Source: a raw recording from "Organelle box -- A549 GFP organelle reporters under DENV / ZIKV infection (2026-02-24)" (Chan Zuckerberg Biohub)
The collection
Live human lung adenocarcinoma A549 cells, each well carrying one GFP-tagged organelle marker, are imaged in 3D every 6 hours in two uninfected replicate wells, a Dengue-virus well and a Zika-virus well. The archive also holds machine-predicted nucleus and membrane channels, not shown here.

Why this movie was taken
It is one field of an uninfected control well (B5), for comparison with infected wells filmed with the same marker and fixed contrast. Left panel: GFP-tagged RAB11A, a marker for recycling endosomes, as the archive's maximum projection, which may not span the cells' whole depth. Right panel: label-free phase of the same field, one plane, reconstructed from brightfield. Spinning-disk confocal; 0.352 µm per pixel. Only 4 frames, at 0, 6, 12 and 18 h after the first frame; in infected wells filming began a few hours after virus was added. Cells can move, divide or detach unseen between frames. Fluorescence is reduced in size and shown with gamma 0.7; the brightest parts can saturate. No correction for bleaching, drift or focus was added. Fields of one well may overlap and are not independent replicates. The field was not chosen for what it shows.

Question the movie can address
Without virus, how do the RAB11A signal, cell shape and cell coverage compare across the four time points?

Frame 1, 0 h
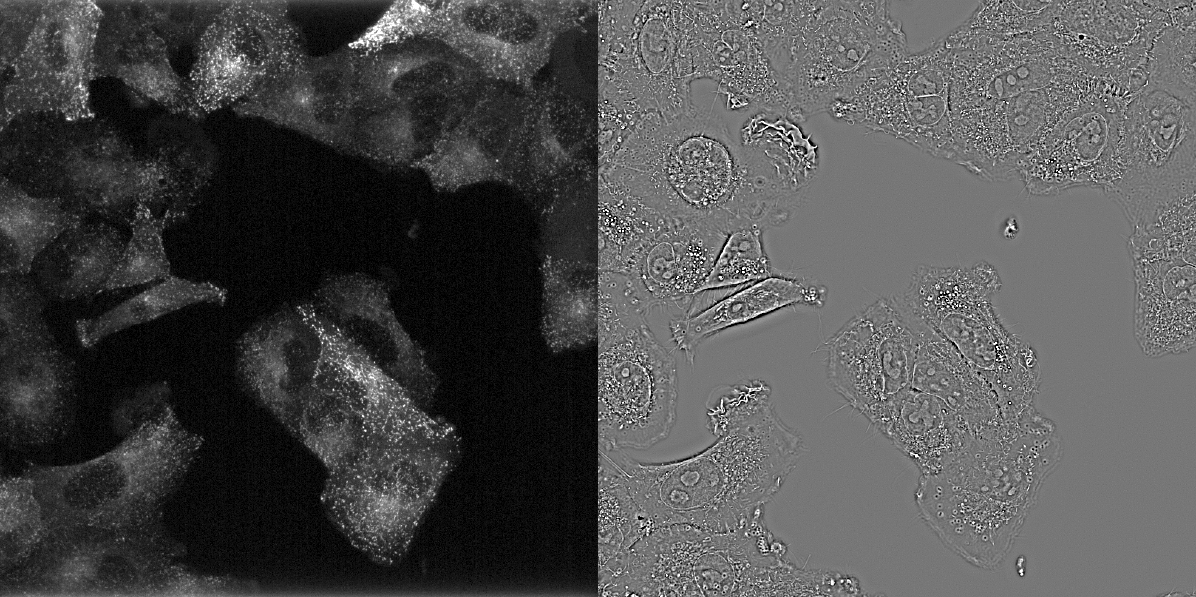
These A549 cells, an epithelial line from human lung adenocarcinoma, are continuously internalising membrane and returning much of it to the surface, and RAB11A marks the recycling part of that circuit. In general, GTP-bound RAB11A sits on recycling endosomes, where its effectors engage motors that carry vesicles between a compartment near the centrosome and the cell periphery. The GDP-bound form is held in the cytosol. With no virus present, this well shows how much recycling endosomes, cell shape and coverage vary on their own over 18 h, the baseline for the Dengue and Zika wells.

The cells are now subconfluent: flattened sheets and a small island leave about a third of the field as open substrate, and a few slender cells lie at the edge. RAB11A appears as many discrete puncta over a diffuse haze, probably cytosolic protein plus unresolved vesicles, with nuclei largely dark. Several cells have a brighter juxtanuclear focus, consistent with a pericentrosomal pool, while others gather puncta at tips and margins, where recycled membrane could support protrusion. Signal differs greatly between neighbours, probably through unequal tag expression. One cell beside the gap has a granular centre about 23 µm across. RAB11A lies over it instead of being excluded as from the other nuclei, and two smooth, RAB11A-poor lobes with nucleolus-like bodies show at its edges, so a lobed nucleus under crowded organelles is likelier than prophase chromatin. Rough, folded cell edges suggest ruffling, though the isolated one could be a dying cell.

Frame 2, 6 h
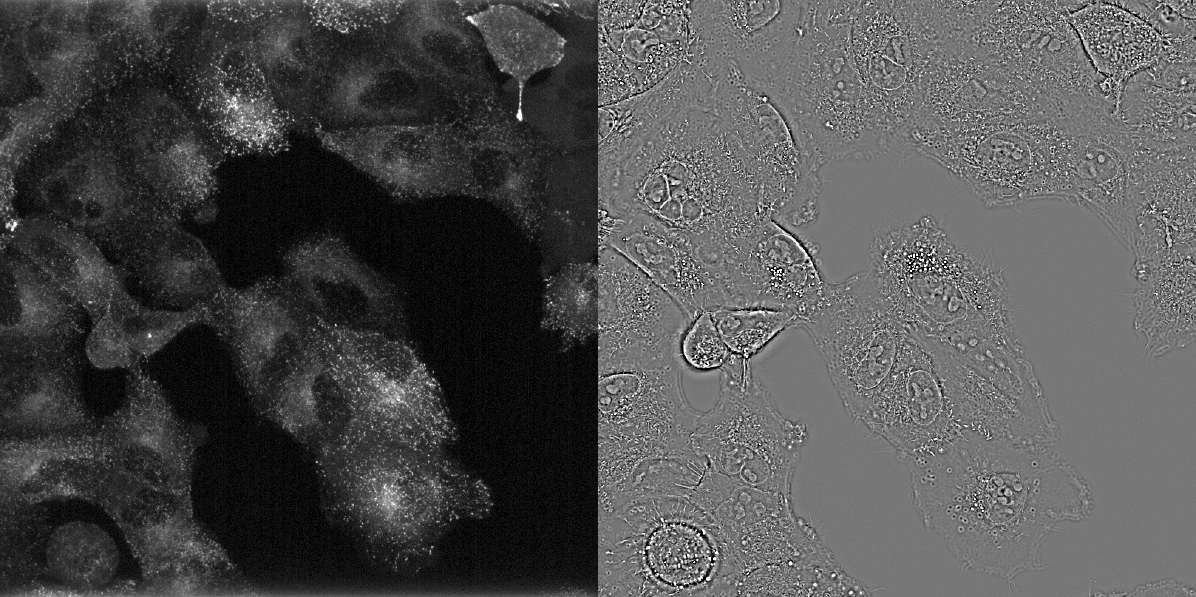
The uninfected cells have moved and spread into open substrate, which now makes up between a fifth and a quarter of the field, and the island touches the neighbouring sheet through a narrow bridge. Migration and spreading probably account for most of this, since 6 h is only part of a typical A549 cycle. Two island cells keep the juxtanuclear RAB11A foci they had at 0 h, with similar peak signal, so their central recycling pool has held its place and strength. The row of puncta along one cell border has loosened, probably as contacts changed, and the outermost cell has extended a thin lamella with puncta inside it.

Near the corner of the sheet, a newly round cell about 24 µm wide, with fibres radiating from it, has RAB11A spread as haze and fine puncta without a focus. Its mean signal matches the field average, so the pool has dispersed rather than been lost. This suggests mitotic rounding, although detachment could look similar. Where the slender pair lay, two compact cells now sit together, either the same pair contracted or daughters. Where a flat, RAB11A-rich cell with a dark nucleus lay, a compact cell of similar brightness now has a diffuse body and trails a bright-tipped process, probably a retraction fibre. Close to the earlier granular centre, a cell shows a nucleus-like structure of several lobes, at least two excluding RAB11A; it is probably the same cell seen more clearly, with abnormal division one possible origin.

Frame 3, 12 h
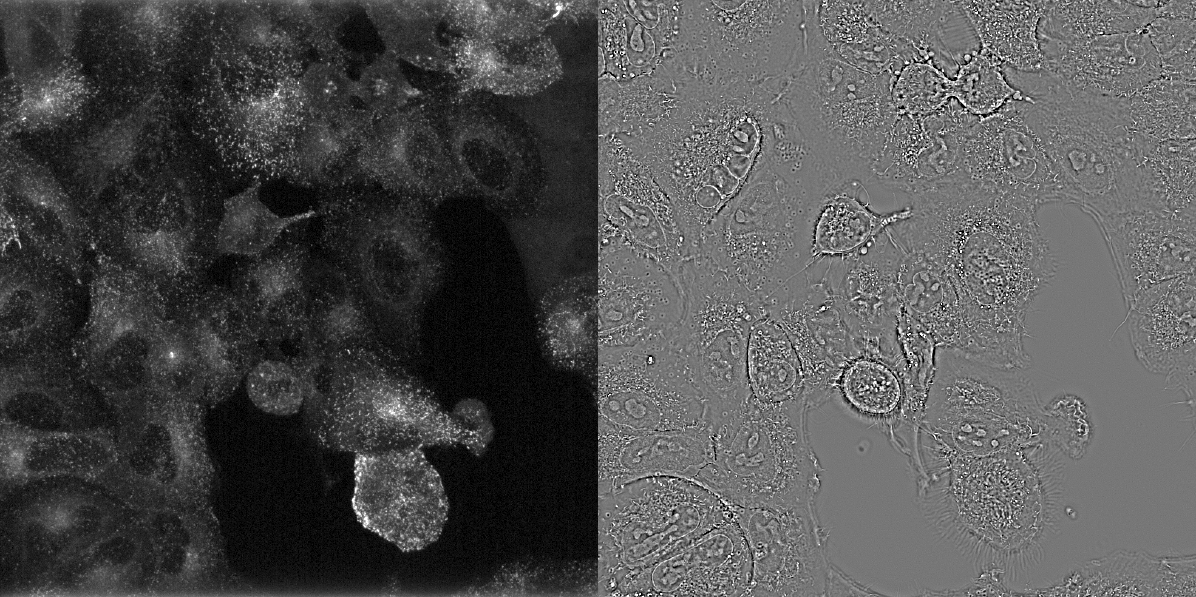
The uninfected cells have closed about half of the space they left at 6 h, joining the island to the surrounding sheet and leaving about a seventh of the field bare. Migration and spreading probably did most of this, with division contributing. The earlier round cell has gone, and on the same spot two flattened cells lie side by side with parallel nuclei and a RAB11A focus on the outer side of each. The round cell had probably been in mitosis, and its daughters have respread and rebuilt their recycling pools as mirror images.

Two compact cells joined by a waist about 5 µm wide look like daughters in cytokinesis. Each holds a small central RAB11A cluster, and the waist shows no enrichment. In other cells, Rab11 endosomes gather at centrosomes before abscission (PMC8933627), and the Rab11 effector FIP3 moves from the centrosomes to the furrow and midbody (PMC3310825), so this pair may still be at the centrosomal stage. A rounded cell near the old gap has scattered puncta around a dark central zone, possibly condensed chromosomes.

In the island, a cell has pulled inward, leaving radial retraction fibres. It has lost its juxtanuclear focus, with RAB11A through the body and along the rim, perhaps reflecting early mitotic rounding, while its neighbour keeps its focus. The compact, RAB11A-rich cell of 6 h has given way to a flat one of similar brightness with a dark nucleus and a focus beside it, so such rounding can reverse or end in division. The brightly punctate cell beside the old gap has spread, its vesicles fanning out from a central focus. The lobed structure persists as a chain of compartments in a different, dim cell, which argues against rapid death.

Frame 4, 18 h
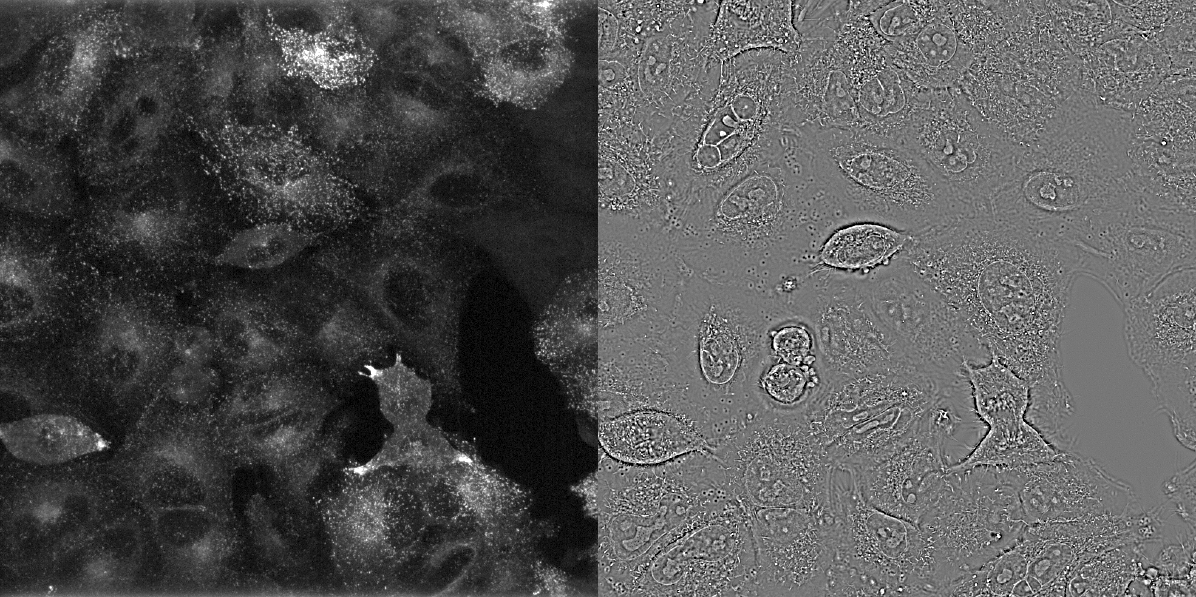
The uninfected cells have moved and spread over most of the remaining substrate, leaving about a twentieth of the field bare, mainly as a narrow strip. Where the retracted cell sat, two flattened cells separated by a visible border now hold RAB11A foci beside dark nuclei. This fits recycling pools re-forming around centrosomes after division, although the neighbouring island cell could account for one. About 9 µm from where the rounded cell stood, two slim parallel nuclei lie together with a RAB11A focus on the outer side of each, the same mirror arrangement as the pair formed earlier, which still lies side by side. That rounded cell therefore probably divided and its daughters have flattened within 6 h.

An hourglass-shaped cell concentrates RAB11A at its tips and corners over a diffuse body. Recycling endosomes may be supplying membrane to these protrusions, but thin, folded edges could also brighten. The broad waist could mean cytokinesis or a cell squeezing between neighbours. Two lens-shaped cells also stand out from the flat sheet, one with a bright tip, so compact cells with RAB11A-rich ends are part of normal behaviour here. Two small, blebbing round cells touch about 30 µm from the earlier rounded cell, either new daughters or dying cells.

The cytokinetic pair is no longer round, probably respread. The lobed structure remains in a dim cell; several compartments exclude RAB11A and some contain nucleolus-like bodies, which favours nuclear lobes, though the smooth ones could be vacuoles. Across 18 h coverage rises, while local RAB11A differs about threefold across the sheet in every frame and its average over covered area falls far less, a caution when judging infected wells.

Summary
RAB11A helps return internalised membrane to the surface, and A549 cells rearrange this recycling pool as they move, spread and divide. At 0 h the uninfected cells form flattened sheets and an island around open substrate, with puncta over a diffuse haze and brighter juxtanuclear foci in some cells. By 6 h the island touches the sheet, and two of its cells keep their foci. One round cell, probably mitotic, has dispersed RAB11A without a focus.

By 12 h two flattened cells with parallel nuclei and mirrored RAB11A foci occupy that round cell's place. The island has merged with the sheet, two compact cells joined by a waist suggest cytokinesis, each with a central RAB11A cluster, and a retracted cell carries RAB11A through its body and along its rim. By 18 h a second mirrored pair lies close to where another cell had been round, two cells with juxtanuclear foci occupy the retracted cell's place, an hourglass-shaped cell has bright tips, and only a narrow strip remains open. Spreading, migration and probably division closed the gap, but the 6 h intervals prevent most cells from being traced.

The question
The movie answers this partly. Coverage is clearest: open substrate falls from about a third of the field at 0 h (29–37%, depending on whether phase texture or RAB11A defines the cells) to 21–26% at 6 h, 12–18% at 12 h and 3–6% at 18 h. Three other control fields, one from this well and two from the replicate well, also fill in, though one still has about a sixth open at 18 h. Most cells stay flat and spread, while slender cells at 0 h and round, lens-shaped or retracted cells at later times appear among them. RAB11A stays punctate over diffuse signal in all frames, with no consistent redistribution. Its mean over covered area falls by about 8% here and 5–16% in the other control fields (by about a fifth here if only well-filled areas are counted, mostly in the first 6 h), while local signal differs about threefold within each frame. Thinning, unequal expression, bleaching or focus could explain the small fall. Few fields from two wells cannot define normal variation, so segmented cells are needed.

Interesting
1. RAB11A foci seem to disperse and re-form through division. The round cell at 6 h lacks a focus, the cytokinetic pair at 12 h has one cluster per cell, and mirrored foci flank paired nuclei at 12 and 18 h. Other work places Rab11 endosomes at centrosomes before abscission (PMC8933627). Confidence is moderate that these are divisions and lower for the order within one cell, because no division was followed; minute-scale imaging with DNA and tubulin labels would test it.

2. RAB11A signal is bright at the tip of a trailing process at 6 h and at tips and corners of narrow cells at 18 h. Recycling membrane may gather where cells retract or remodel adhesions, but folded membrane or thickness could cause this. Confidence is low; a membrane label for ratio imaging, plus a cytosolic GFP control, would separate them.

3. A lobed structure appears in nearby positions in a dim cell at 6, 12 and 18 h, and probably at 0 h under crowded granules. Its compartments mostly exclude RAB11A and some hold nucleolus-like bodies, so a multilobed nucleus tolerated after faulty division is the likelier reading, with large vacuoles possible for the smooth ones. I am fairly confident it recurs, less so of its identity or that one cell carries it. The archive's nucleus channel, DNA and lamin staining, and denser tracking would decide.

